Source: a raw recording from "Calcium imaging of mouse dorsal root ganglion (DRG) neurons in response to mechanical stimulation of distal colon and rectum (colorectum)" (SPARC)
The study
Mouse colorectum, spinal nerves and attached DRGs are kept alive in warm Krebs solution. The colorectum is stimulated mechanically (distension, mucosal shear) and then chemically, while whole ganglia are imaged to find which sensory neurons respond and where they lie.

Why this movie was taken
One of many raw recordings across spinal levels and mice, not chosen for what it shows. L1 ganglion, female, 15.5 weeks, saline group. The stimulus, read from the file name, is probably graded distension (15 to 60 mmHg); onset times are not recorded. VGLUT2 sensory neurons express GCaMP6f (brighter when calcium rises); only a small share of a ganglion's neurons serve the colon. Widefield. Top: fluorescence as deposited, reduced in size. Bottom: same field, aligned, each spot's rise over its baseline relative to its surroundings (black none, white 4%), lightly smoothed in space and time; it hides field-wide changes, and focus shifts, movement or debris can light it up. Rings or crescents there when tissue shifts are probably dust. 175 frames, 0 to 34.8 s, one in 12 kept, so brief events can be missed. Scale not recorded.

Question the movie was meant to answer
Do any neurons in this ganglion change calcium during the recording, and if so which, when and for how long?

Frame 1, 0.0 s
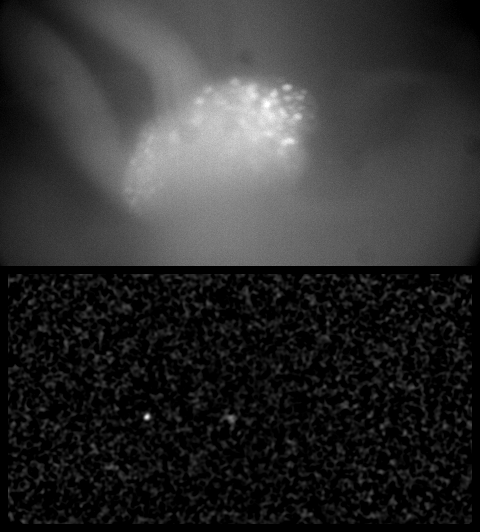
This is an L1 dorsal root ganglion, a cluster of sensory cell bodies beside the spinal cord, still joined to two pale trunks that are probably nerve or root. Each neuron sends one axon branch to the periphery and one to the cord. When stretch opens mechanosensitive channels in colorectal endings, spikes travel toward the cord and can also invade the soma. There, voltage-gated calcium channels open and GCaMP6f brightens, then dims over roughly a second or more as calcium is cleared. L1 lies within the thoracolumbar supply to the colon, but most of its neurons serve skin, muscle and other viscera, so distension should recruit only a few.

Somata are packed across the ganglion, with the brightest at the end away from the trunks. That steady brightness reflects indicator level, resting calcium and depth, so it does not mark active cells. Against this quiet population, one soma-sized spot near the trunk-side end already stands above its own baseline, and a fainter, broader patch lies mid-ganglion, perhaps a deeper, blurred neuron. The first is probably a neuron with raised calcium whose onset preceded the recording. Whether distension or spontaneous firing drove it cannot be told yet; a soma-like decay in place would argue against debris.

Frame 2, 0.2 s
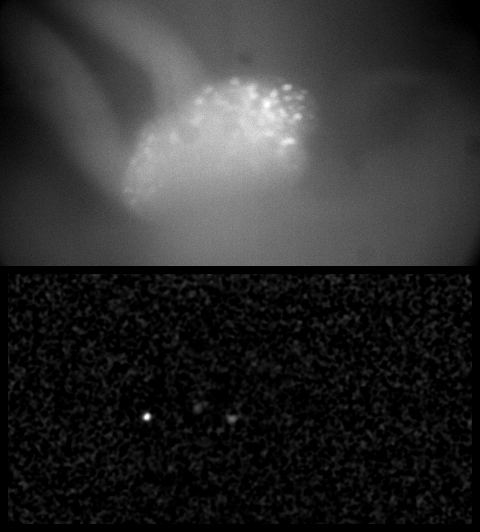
The neuron near the trunk-side end still has raised calcium, and its signal is slightly stronger and broader than 0.2 s ago while staying in place. GCaMP6f from a single brief spike would usually be near its peak or starting to fall by now, so the soma was probably caught late in its rise or is still receiving spikes. Holding position favours a cell over drifting debris, but the decay is still needed as a test.

The fainter mid-ganglion patch persists and is now more compact, which makes a deeper, blurred neuron more likely than noise. A third, dimmer patch has emerged between the two. It could be another soma beginning to load calcium, but it is weak, and the background flicker has also dropped, probably because the smoothing has more frames to average here, so this is only a candidate. The rest of the ganglion stays quiet, including its brightest somata.

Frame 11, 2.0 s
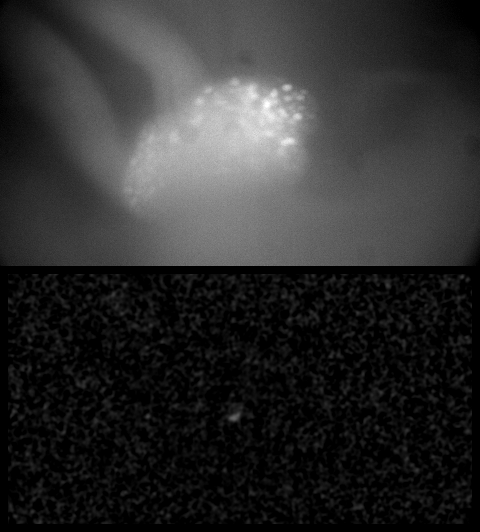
The neuron near the trunk-side end has stopped receiving spikes, or nearly so, and is clearing its calcium load. Its signal stays strong to about 0.8 s, then falls steadily in place and is barely above background by 2.0 s. A smooth fall that halves in about 0.6 s, confined to one soma-sized spot, is the decay expected of GCaMP6f as pumps, exchangers and internal stores remove calcium, so this is very probably a real neuronal transient and not debris. The display tops out at 4%, so the early plateau could hide a peak. A brief burst ending near the start would fit; sustained firing into this period would not.

The dim third patch faded by about 1.2 s, too weak to call a response. The mid-ganglion patch persists at a little over 1%, with only a small change of outline. The ganglion itself stays still over these 2 s, so sideways tissue movement is a poor explanation; a deeper, blurred neuron, or two overlapping ones, with prolonged calcium elevation fits better, although a small focus change is not excluded. No other soma has joined in, and what drove the first remains unknown.

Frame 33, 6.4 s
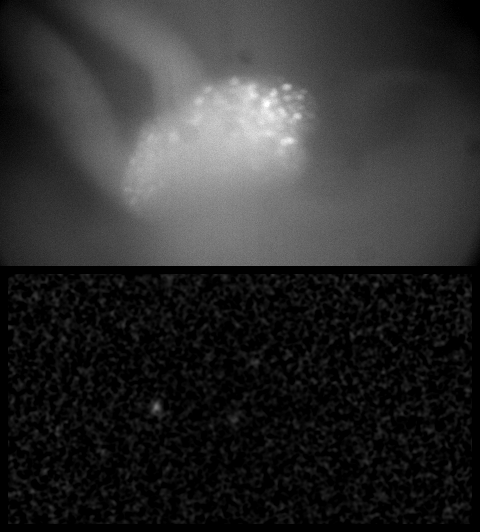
The two trunk-side neurons take on calcium one after the other following about 2.5 s of quiet. The first cell finishes clearing its load by 2.8 s, fires a brief burst at its own site from about 5.2 s, peaks near 5.4 s and fades by 6.2 s. From about 6.0 s a rounder spot grows one soma farther toward mid-ganglion and is the stronger by 6.4 s. The paired, oblique signal at 5.6 s includes a faint half lying between the two, so overlap of the cells or a third soma there cannot be excluded. A decay in place would confirm a separate neighbour.

The whole ganglion is displaced by a small fraction of a soma at about 5.7 s and stays displaced. A pull passed along the nerve as colonic pressure steps up could do this, and the neighbour's rise follows within a few tenths of a second. The first cell's burst starts just ahead of the movement, so it is less clearly evoked.

The mid-ganglion patch declines to about half a percent by 4 to 5 s, strengthens again from 5.2 s with the first cell, and dims by 6.4 s. It also starts before the movement, which favours a neuron over a common shift. Most somata stay quiet, so any recruitment is sparse.

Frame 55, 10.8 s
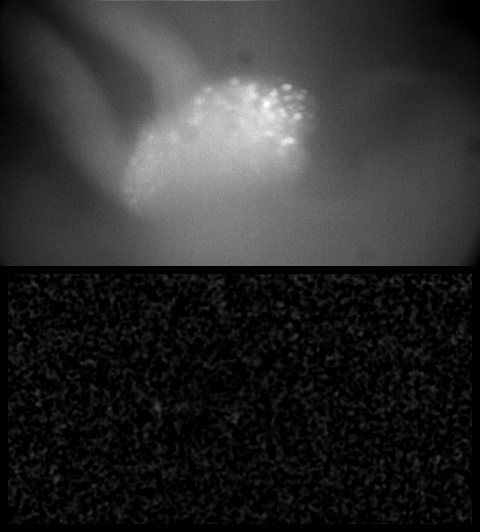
The second trunk-side neuron fires for more than 4 s in several volleys. Its calcium peaks near 7.2 s, sags by 8.2 s, recovers by 8.8 s, falls to under half its peak by about 9.8 s, reloads at 10.2 s and is declining again at 10.8 s. The fixed, soma-sized spot passes the test set last time: this is very probably a neighbour of the first neuron and not that cell displaced by movement. Slow clearance would give one smooth tail. The repeated rebounds show that spikes kept arriving at a generally falling rate, and the final fall halves in about 0.8 s, much like the first cell.

The ganglion keeps its displaced position through this bout and begins to slip back only from about 10.4 s, so the displacement lasts close to 5 s. Graded distension in a related preparation uses 5 s pressure steps (PMC6513768), so this may be one step, with the neuron responding for as long as the gut is stretched and partly adapting. Stimulus times are not recorded, so that is an inference, and spontaneous firing is not excluded.

The mid-ganglion patch fades into the background by about 8 s and stays near it while the trunk-side neuron is active, which argues against a common shift or one drive shared by all. No other soma joins, so recruitment remains sparse.

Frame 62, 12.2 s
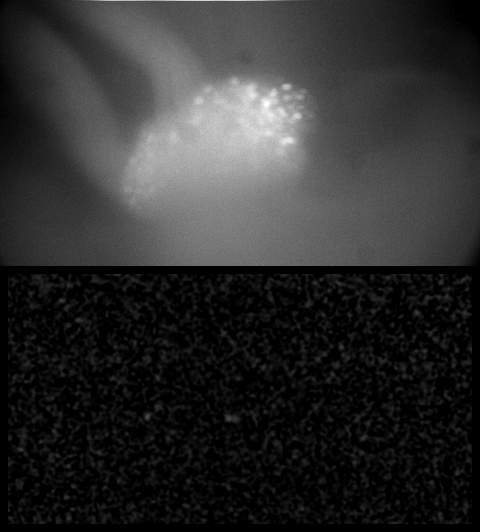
The second trunk-side neuron finishes clearing its calcium just as the ganglion slips back toward its earlier position, its last trace gone by about 11.6 s, so its elevation lasted roughly 5 to 6 s. If the displacement marks a pressure step, the cell fell silent as the gut relaxed. The ganglion's neurons then stay quiet for only a few tenths of a second.

At about 12.0 s the ganglion jumps again in the same direction, and by 12.2 s both trunk-side neurons are starting to load: a small spot at the first neuron's site and a weaker one at its neighbour's. A new stretch of the colon reaching both afferents is the simplest reading, though the spots have only just appeared and a coincidence with spontaneous firing is possible.

The mid-ganglion patch is a trace to 11.4 s, sinks to the flicker by 11.8 s and returns from 12.0 s, broader and flattened. Its return with the jump leaves a small focus change possible, but it again accompanies the first neuron, as at 5.6 s, so a neuron sharing some of that drive is also worth considering. The coming rise and decay should help decide.

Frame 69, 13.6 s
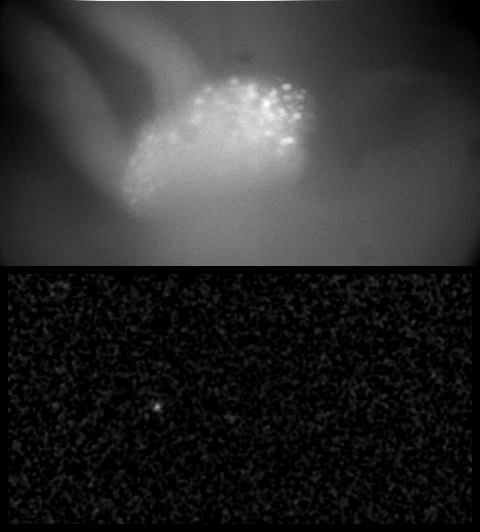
The two trunk-side neurons fire one after the other again, with partial overlap. The trunk-most cell of the pair loads calcium within about 0.4 s, peaks near 12.6 s and clears by 13.6 s, a brief transient that fits a short burst. Its neighbour shows a weak rise alongside it, dips near 12.8 s, then climbs to dominate by 13.6 s, so it probably received a few early spikes and then a stronger volley. Both spots stay separate and fixed while both brighten, which one displaced cell would not readily produce, so two neurons are now much more likely.

This sequence began about 6.6 s earlier too, and both times the ganglion was displaced and held there. The pairing therefore supports a shared drive from outside the ganglion, probably a second distension step, over linked spontaneous bursting; the pressure itself is not recorded, and two events are few. The mid-ganglion patch again rises with the trunk-most cell and fades to a trace by 13.6 s while the ganglion stays displaced, which a simple shift would not explain. No other soma joins.

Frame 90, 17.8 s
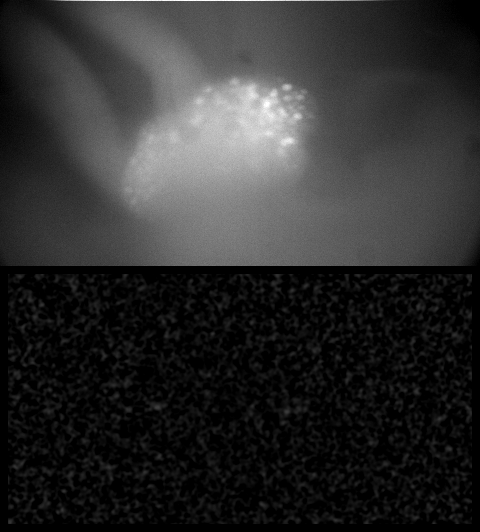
Both trunk-side neurons keep firing in repeated bouts. The trunk-most cell of the pair takes a strong load peaking near 14.4 s, its largest since the start, clears by about 15.5 s, and rises again, more weakly, near 16.2 s. Its neighbour gives a run of volleys, with peaks near 13.7, 14.8, 16.0 and 17.2 s, so one arrives about every 1.2 s and calcium never fully clears between them. Such changing ratios at two fixed sites fit two cells receiving separate spike bursts. After the last volley the neighbour's calcium halves in about 0.6 s, so intrinsically slow clearance does not explain its long elevations.

The ganglion stays displaced until about 16.8 s and then slips back, again after nearly 5 s. The trunk-most cell is quiet by then, and the neighbour's last volley decays as the tissue relaxes, so activity of both cells is largely confined to the presumed stretch.

The mid-ganglion patch brightens again near 14.6 s, close to the trunk-most cell's peak, but outlasts it at 15.6 s and is lost after about 16.4 s, so any shared drive is loose. A faint spot about one and a half somata from the trunk-most cell, toward the ganglion's tip, appears at 16.2 to 16.4 s and again at 17.0 to 17.2 s in the same place. It is a candidate third neuron firing briefly.

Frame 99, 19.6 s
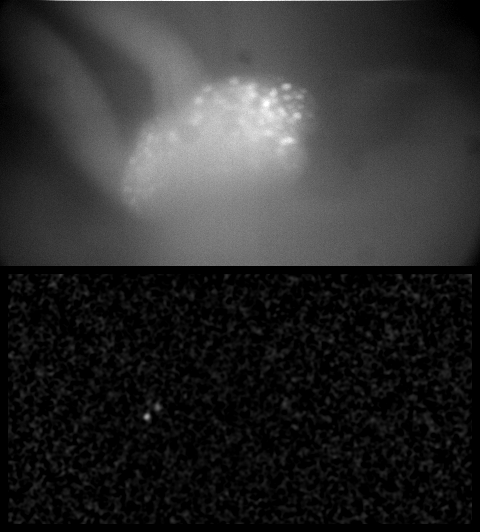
Both trunk-side neurons pause and then take on calcium again almost together. The neighbour clears its last load through 18.0 to 18.4 s while the trunk-most cell of the pair is silent. By 18.8 s both have risen at their usual fixed sites one soma apart. The trunk-most cell keeps climbing to 19.6 s, so it is still receiving spikes, while its neighbour, which had fired more during the previous bout, rises less.

The shared onset follows within about 0.2 s of another jump of the whole ganglion, the third and largest so far. Common drive is now a good explanation: one stretch of the colon, probably a higher pressure step, acting on two overlapping or similar receptive fields. A focus shift could also reveal both at once, but it would not easily explain why one keeps strengthening while the tissue holds still. Since about 12 s the trunk-most cell's bursts have started roughly 1.9, 1.9 and then 2.8 s apart, with a pause while the ganglion was slack, so they do not keep a fixed rhythm.

The candidate third cell nearer the tip shows at most a faint flicker near 19.2 s, and the mid-ganglion patch is absent. A faint flicker near a bright soma at the far end is too weak to count, and the other somata stay quiet.

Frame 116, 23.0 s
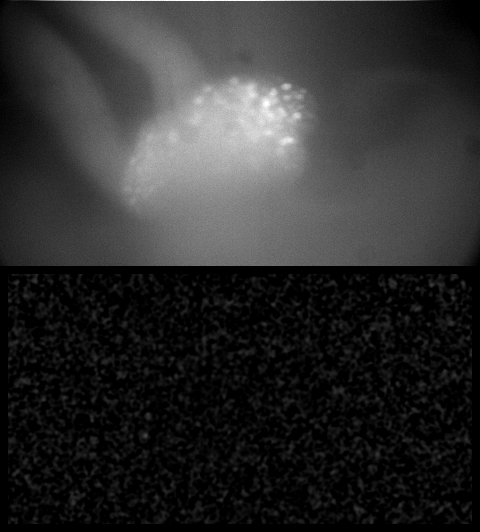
The trunk-side pair stops firing and clears its calcium on separate schedules while the ganglion is still displaced. The trunk-most cell of the pair is already dimmer at 20.2 s and gone by 20.8 s, as expected after a short burst. Its neighbour peaks near 19.8 s, reloads at 20.6 s with a last small volley, and fades to a trace by about 21.6 s. A near-shared onset with different endings suggests a common trigger, with each cell setting its own spike output.

The tissue holds its position to 23.0 s, so if it reports a maintained stretch, both cells have adapted to it within about 3 s, sooner than in the two earlier bouts. Splanchnic muscular afferents are known to adapt faster to maintained distension than pelvic ones (PMC6288476), which fits somata at L1, although a lull in spontaneous firing cannot be excluded.

A dim spot about one and a half somata beyond the trunk-most cell, toward the ganglion's tip, flickers near 21.0 s and returns from 22.4 s to be still present at 23.0 s. It lies at the same site as the candidate third cell of 16 to 17 s. Repeated brief rises at one fixed place, with the tissue still, make a weakly active neuron more likely than a focus shift. The mid-ganglion patch remains absent.

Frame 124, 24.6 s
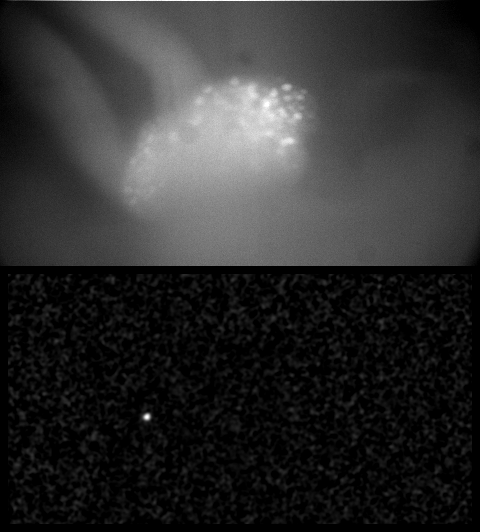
The trunk-most neuron of the pair ends its lull and takes on calcium for more than 1.5 s. Its soma is only a trace at 23.0 s, is clearly raised by 23.4 s, nearly levels off to about 23.8 s, then climbs again and is strongest at 24.6 s, all at the site it has used since the start. A single short burst would already be decaying, so spikes keep arriving, perhaps as two volleys close enough for the second to add to uncleared calcium.

The ganglion slips back from about 23.4 s, so this cell starts firing at the end of the presumed stretch and continues as the tissue relaxes. Steady distension therefore does not explain this bout. Background discharge of the cell, a contraction of the gut or a response to unloading would each fit, and nothing here separates them. Its partner stays quiet, so whatever drives this bout does not have to recruit both cells.

The candidate neuron nearer the tip stays dimly raised to about 23.4 s and is lost by 23.8 s, ending its longest rise of roughly a second. No other soma joins.

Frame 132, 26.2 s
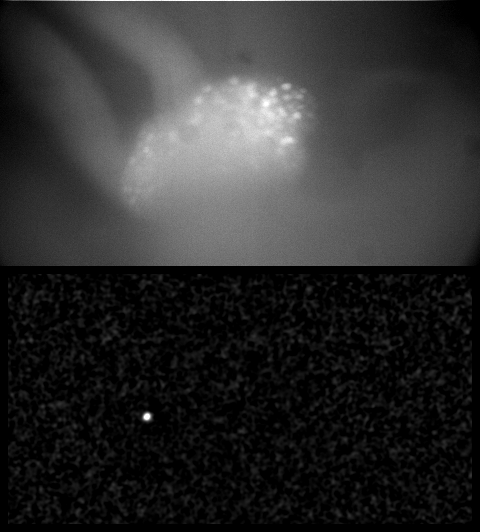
The trunk-most neuron of the pair moves from short bursts to sustained calcium entry. Its signal levels off between 24.6 and 25.0 s, climbs again to about 25.8 s, and is still near its maximum at 26.2 s. The elevation that began around 23 s has now lasted about 3 s, the longest yet for this cell. Its earlier loads halved in well under a second, so spikes must still be arriving often enough to match removal. The 4% ceiling flattens the centre of the soma here, but the raw fluorescence also climbs and then flattens, so the rise is real.

The second climb follows a sudden displacement of the whole ganglion at about 24.9 s, the largest so far, which probably marks the highest pressure step. The cell was already firing before it, so stretch may have boosted an ongoing discharge and did not start it. The signal stays confined to a discrete soma near the ganglion's margin, which favours neuronal activity over a tissue-wide shift.

Its partner, which rose with each of the three earlier displacements, stays silent through this one. It may have adapted or become inexcitable after repeated stretch, or have moved out of the focal plane. The mid-ganglion patch and the tip candidate also stay quiet, so this drive reaches one visible cell.

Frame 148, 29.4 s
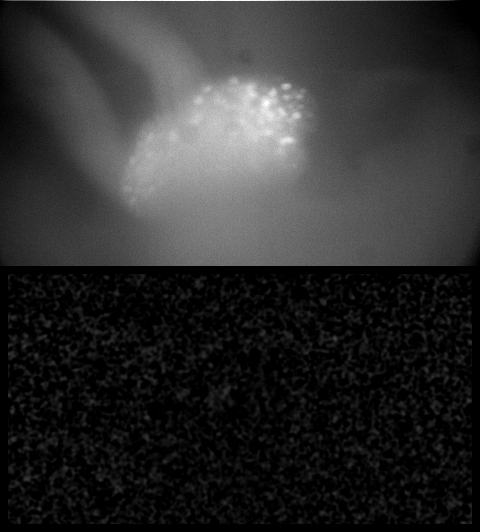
The trunk-most neuron of the pair ends its long discharge and clears its calcium, with one clear reload on the way. Its signal drops steeply between 26.4 and 27.4 s, so spiking slowed or stopped and removal overtook entry. A rise at the same soma from 27.4 to 28.0 s recovers to about half the plateau, which suggests a further short volley. It then falls again and is lost by about 29 s. Slow clearance of a large load would give a smooth tail without that rebound.

The whole elevation lasted nearly 6 s, close to the partner's long bout between 6 and 11 s, so both cells can fire for several seconds. The ganglion stays displaced throughout, so if the gut is held stretched the declining output fits adaptation; spontaneous discharge running down would look the same.

The candidate neuron nearer the tip gives another brief, dim rise at 29.0 to 29.2 s, at its usual site and with the tissue still, which adds to the case for a weakly active cell. By 29.4 s both trunk-side neurons are quiet. A faint, diffuse haze at mid-ganglion barely exceeds the flicker.

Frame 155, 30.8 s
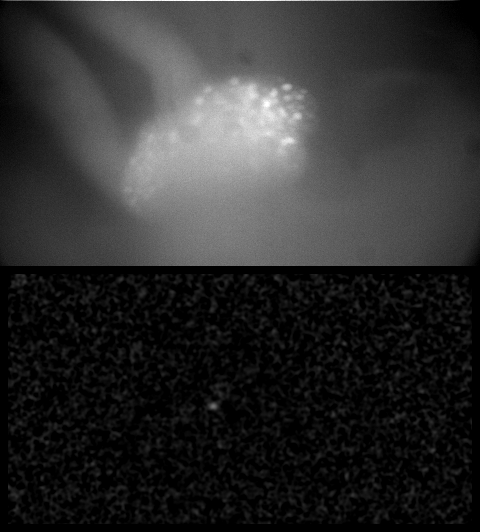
The trunk-most neuron of the pair fires a short burst, and a mid-ganglion neuron probably begins to load calcium just as the first clears its own. The trunk-side spot is barely a trace at 29.4 s, rises by 29.6 s, peaks around 29.8 s, is weak by 30.4 s and gone by 30.6 s. A transient of about a second fits a few spikes followed by prompt clearance. It lies exactly where the long discharge was seen, so it is that cell and not its partner.

At mid-ganglion, a compact, soma-sized spot emerges at the edge of the earlier haze by 29.6 to 29.8 s, strengthens to 30.4 to 30.6 s and is slightly dimmer at 30.8 s, fixed in place. It lies about one and a half somata closer to the trunk-side pair than the broad patch seen before 17 s, so it is probably a different cell. The ganglion slips back only from about 30.0 s, after this rise has begun, and the trunk-side signal falls meanwhile, so a common tissue shift is a poor explanation. If the displacement reports distension, both cells started late in a step, near its release. Its decay will be the test. Most other somata stay quiet.

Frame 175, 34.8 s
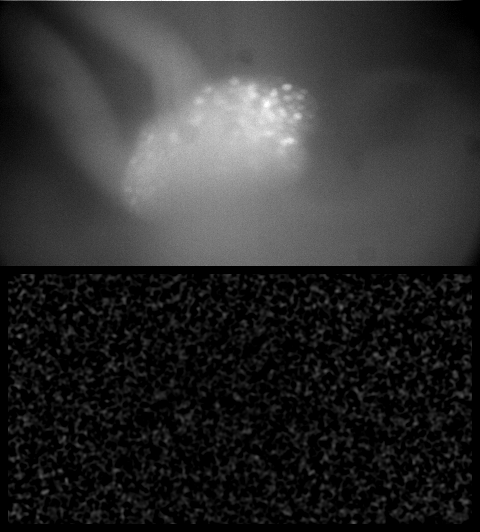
The mid-ganglion neuron stops firing and clears its calcium in place, passing the test I set. It is down to about half by 31.4 s and lost by 32.4 s, so the elevation lasted between 2 and 3 s. That supports a short burst in a real neuron, at a site separate from the earlier, broader patch.

As it falls silent, the trunk-most neuron of the pair fires a few last spikes: its usual spot rises at 32.2 s, peaks near 32.4 s and is gone by about 33.2 s. The ganglion has by now settled back and is not moving, so this burst needs no new stretch and looks like background discharge. The ganglion then stays quiet to the end; the stronger field-wide flicker at 34.8 s probably comes from smoothing with fewer frames, not recruitment.

Over the recording, two trunk-side neurons very probably fired repeatedly, for about 1 to 6 s at a time, with a probable third at mid-ganglion and a weaker candidate near the tip. The partner cell fired with the first three of four sustained displacements of the ganglion, as a distension-sensitive afferent would. The trunk-most cell also fired outside them, so at least part of its activity is probably spontaneous.

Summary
Dorsal root ganglion neurons carry signals from peripheral endings to the spinal cord. Spikes that invade the soma open calcium channels, GCaMP6f brightens, and pumps and stores then clear the calcium. Here nearly the whole ganglion stays quiet while two neighbouring somata near the trunk-side end very probably fire repeatedly.

The ganglion is displaced four times, each for nearly 5 s and each farther: about 5.7 to 10.4, 12.0 to 16.8, 18.6 to 23.3 and 24.9 to 29.9 s. These probably mark the four pressure steps passed along the nerve.

The trunk-most cell of the pair is active at 0 s, clears by 2.8 s and fires briefly near 5.4 s. Its neighbour fires in volleys from about 6 to 11.5 s, 12.2 to 18.3 s and 18.7 to 21.8 s, then stays silent. The trunk-most cell fires short bursts between 12 and 20.5 s, a long discharge from about 23 to 28.8 s, and brief bursts near 30 and 32.4 s. A mid-ganglion neuron probably fires from about 29.6 to 32.2 s. An earlier, blurred patch at another mid-ganglion site is raised from 0 to 6.5 s and 12 to 16.4 s. A weak spot nearer the tip rises briefly several times between 16 and 29 s.

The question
Partly answered. Two neurons very probably change calcium, a third probably does, and the patch and tip spot are candidates. The trunk-most cell's elevations last from about 1 s to nearly 6 s; the neighbour's bouts last about 3 to 6 s and contain repeated volleys, about 1.2 s apart in the second. Calcium halves in about 0.6 to 0.8 s in both cells. The mid-ganglion neuron's event lasts 2 to 3 s. By 34.8 s none stands out.

Stimulus times are not recorded, but the ganglion's movement gives indirect ones. The same staircase appears in the other distension recording of this ganglion and not in a shear recording, and a related preparation used four 5 s steps (PMC6513768). The neighbour fires with the first three displacements here, and its site follows a similar pattern in the other distension recording, so it is probably distension-sensitive. The trunk-most cell is not tied to the steps overall and fires before the first and after the last, so much of its activity may be spontaneous. Weak, deep, very brief or field-wide responses could be missed.

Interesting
First, the neighbour responds for about 5 s, then 6, then only 3, and not at all to the largest displacement. It may adapt or become inexcitable with repeated stretch; splanchnic muscular afferents adapt faster than pelvic ones (PMC6288476). A small focus change at the last step could also hide it. Moderate confidence in the pattern, low in the cause. Test by recording pressure simultaneously and giving the steps in random order with longer rests.

Second, the two most active neurons lie about one soma apart and sometimes rise together (12.2 and 18.8 s), sometimes alone (26.2 s). Joint onsets follow displacement, so shared stretch is the simpler reading. Coupling through satellite glia is less likely: dye coupling was absent in 3-month-old mice and appeared with age (PMC9916822), and this animal was 15.5 weeks old. Low confidence. Test with focal colorectal probing, then a gap-junction blocker; cutting the nerve peripherally would show whether the trunk-most cell's extra discharge is intrinsic.

Third, the brightest somata, at the far end, show no convincing transients, while the active pair has modest resting brightness. High resting signal may reflect more indicator, shallower depth or raised calcium, and could also make small relative rises harder to see. Moderate confidence in the pattern. Test by stimulating the spinal nerve and comparing responses with resting brightness.

